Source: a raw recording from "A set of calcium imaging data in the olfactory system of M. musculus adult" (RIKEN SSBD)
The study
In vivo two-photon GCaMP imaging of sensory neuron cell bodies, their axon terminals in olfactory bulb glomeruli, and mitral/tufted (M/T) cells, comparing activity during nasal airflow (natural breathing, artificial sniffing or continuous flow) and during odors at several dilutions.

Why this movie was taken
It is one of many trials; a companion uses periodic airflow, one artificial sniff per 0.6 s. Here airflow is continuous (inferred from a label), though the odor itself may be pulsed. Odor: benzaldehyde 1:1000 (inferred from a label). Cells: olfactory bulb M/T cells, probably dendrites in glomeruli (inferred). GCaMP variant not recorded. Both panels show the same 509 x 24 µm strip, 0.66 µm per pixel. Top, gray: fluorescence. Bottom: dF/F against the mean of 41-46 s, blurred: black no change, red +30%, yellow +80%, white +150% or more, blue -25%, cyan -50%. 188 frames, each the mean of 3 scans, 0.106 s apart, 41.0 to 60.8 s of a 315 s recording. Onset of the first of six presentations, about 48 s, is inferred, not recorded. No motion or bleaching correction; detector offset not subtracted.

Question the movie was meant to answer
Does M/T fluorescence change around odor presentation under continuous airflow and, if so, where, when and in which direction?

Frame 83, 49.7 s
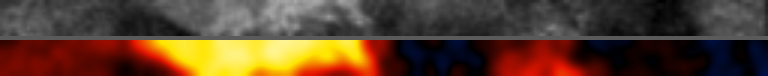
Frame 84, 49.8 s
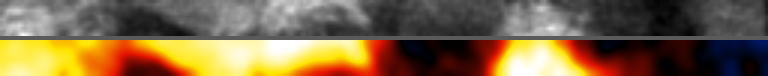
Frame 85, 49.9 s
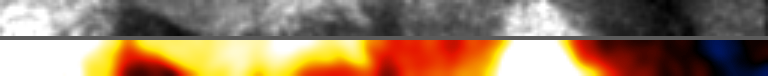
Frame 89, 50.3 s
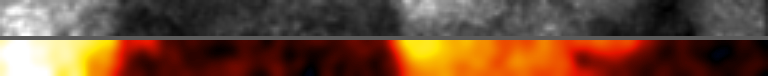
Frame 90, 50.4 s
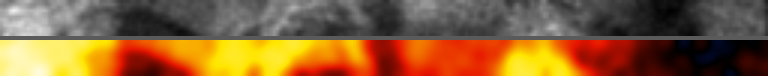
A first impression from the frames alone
Two sets of glomeruli alternate in near antiphase for two cycles. Seen: the band and core are bright at 49.8-50.0 and 50.4-50.5 s. At 50.3 and 51.0 s the band is near its mean while mid-strip and the small patch past the core stand out. The four units are interleaved along the strip, so this is not a travelling wave. The far end starts with the early set but outlasts it. Inference: M/T tufts may fall into early and late classes, set by sensory latency or by feedforward inhibition delaying the late class. Established: phase differences between M/T cells, including tufted versus mitral, have been described relative to breathing. Here they appear under airflow labelled continuous, which raises the question of what supplies the phase reference. There are only two cycles in one trial.

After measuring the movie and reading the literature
Neighbouring smell units respond in a staggered order
In two recordings of one strip of mouse brain, five neighbouring smell-processing units lit up in nearly the same staggered order whether air flowed steadily or in puffs, and under steady flow two bursts of this staggered response look like two groups taking turns.

Tests that could not be run come first: the other five presentations, other dilutions, unaveraged scans, sensory terminals and stimulus traces are not available. The two-burst alternation is therefore one event in one trial, and its cause is untested.

The strip contains the tuft signals of mitral and tufted cells (inferred in the record) in several neighbouring glomeruli during benzaldehyde under airflow labelled continuous. Two bursts are real in 5 of 5 responding units, with peaks of 150-570% against a baseline scatter of 3-11%. The right end stays within 6%. Motion in the plane is negligible; a modest loss of texture correlation leaves small axial movement possible but cannot give changes of this size.

The description as two sets in antiphase is only partly right. Two of four units, mid-strip and patch, are anticorrelated with the band; core and left end are positively correlated with it. Onsets form three steps: band, then core and left end 0.13-0.16 s later, then mid-strip and patch 0.29 s later. Lags shorten in burst 2 in 4 of 4 units, so phase is not conserved. Decay differences do not explain the lags, which survive deconvolution.

The order itself is stable. Nine of ten unit pairs keep their order between bursts, and nine of ten between this movie and the periodic-airflow movie, with one tie and no reversal each time. Delaying the band's trace by lags taken from the periodic movie reproduces the other four traces (r 0.79-0.91) and predicts the anticorrelation of the late units. Fixed stagger plus two driving events is thus sufficient. The left end fits worst, and the second burst is measurable in only two of five units in the periodic movie, which count against a complete account. The 0.93 pixel correlation reflects a handful of units.

No shared rhythm was found outside the response under continuous flow, while the same test finds the sniff rhythm in strongly modulated units of the periodic movie. This agrees with rat work where continuous clean air induced no slow rhythm (PMC3027679). Fluctuating odor delivery, rebound from inhibition and an odor-triggered oscillation remain open for burst 2.

Each movie frame averages three scans, so D/A and C/E ranks are below the sampling interval. Averaging and frame phase cannot make lags of 0.25-0.29 s or make them differ between units seen in the same frames. The excerpt hides five presentations.

Glomerulus-related latency is known in M/T output (PMC6597857) and in its glutamate input (PMC8059884). What may be new is the similar order under continuous flow, but the probable source paper was not opened and may report it.

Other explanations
Not mutually exclusive.

1. Two discrete cell classes (tufted-early, mitral-late). About 0.05. Cell type is not identified here. Against: three latency steps, each a different glomerulus or pair; PMC6597857 found the dynamics of mitral and tufted cells largely overlapping.

2. Feedforward or lateral inhibition delays the late units. About 0.2 as a contributor. B falls to -0.34 at 51.4 s, consistent with suppression, but its link to the lag is untested.

3. Different calcium decay. Under 0.05: lags persist for all four decay constants.

4. An ongoing rhythm or the animal's own breathing gives the phase reference. About 0.05. In B the autocorrelation at 0.64 s is 0.00-0.02 under continuous flow, against 0.59 pre-odor in the periodic movie. Limits: the same test is also weak for D in the periodic movie before odor (-0.04), so absence in weakly modulated units counts for little; F has values of 0.19 and 0.14 at lags of 0.42 and 0.53 s after the response.

5. Odor-triggered oscillation. About 0.12.

6. Two odor events from valve or airflow fluctuation. About 0.35 as the source of burst 2. No stimulus trace. The compressed onsets in burst 2 fit it.

7. Motion, display or averaging. Under 0.05 for effects of 50% to 570%; axial movement not fully excluded.

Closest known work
Nearest opened: PMC6597857 (passages read). Same: staggered, glomerulus-related M/T latencies under artificial inhalation, with multiphasic excitatory responses possible; mitral and tufted dynamics overlap. Differs: single inhalations at 0.25 Hz, no continuous flow. Left as new, if the source paper does not show it: one odor in one strip giving nearly the same latency order under continuous and periodic flow, with two bursts.

PMC8059884 (passages read). Same: glomerulus- and odor-specific onset latency of glutamate input, consistent across inhalations. Differs: glutamate, inhalation-driven.

PMC12236928 (preprint, passages read). Same: glomeruli ranked by latency, benzaldehyde included. Differs: awake, first inhalation.

PMC3027679 (passages read). Same: continuous clean airflow induced no slow rhythm. Differs: rat LFP and units.

PMC8578712 (passages read): blocking excitation lengthened latency in one group of glomeruli but not in piriform-projecting cells.

PMC7378796 (passages read): sniff-locking of sensory and M/T signals.

PMC13330860 (passages read): human bulb theta aligned by sniff initiation. PMC3610170 (queried, no matching passage).

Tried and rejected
Global brightness change: F flat. In-plane motion: none at the F edge; registration of regions dominated by the response failed and was discarded. First centroid-latency map (pixel rho 0.64) had a window that included the start of burst 2; replaced by half-rise times (rho 0.93). Baseline airflow phase as predictor of odor lag: clean-air lags behind B in the periodic movie are D 0.04, A2 0.04, A 0.11, C 0.08, E 0.01 s and F -0.24 s, which does not match the odor lags of C and E. Contamination of E by D: E's upper rows alone rise later (50.02 s, against 49.94 s for all of E), so D's light makes E look earlier than it is; E stays late. Noise bootstrap gives errors near zero and understates the true error; moving the frame boundaries shifts half-rise by at most 0.012 s, but this used an interpolated trace and is a lower bound.

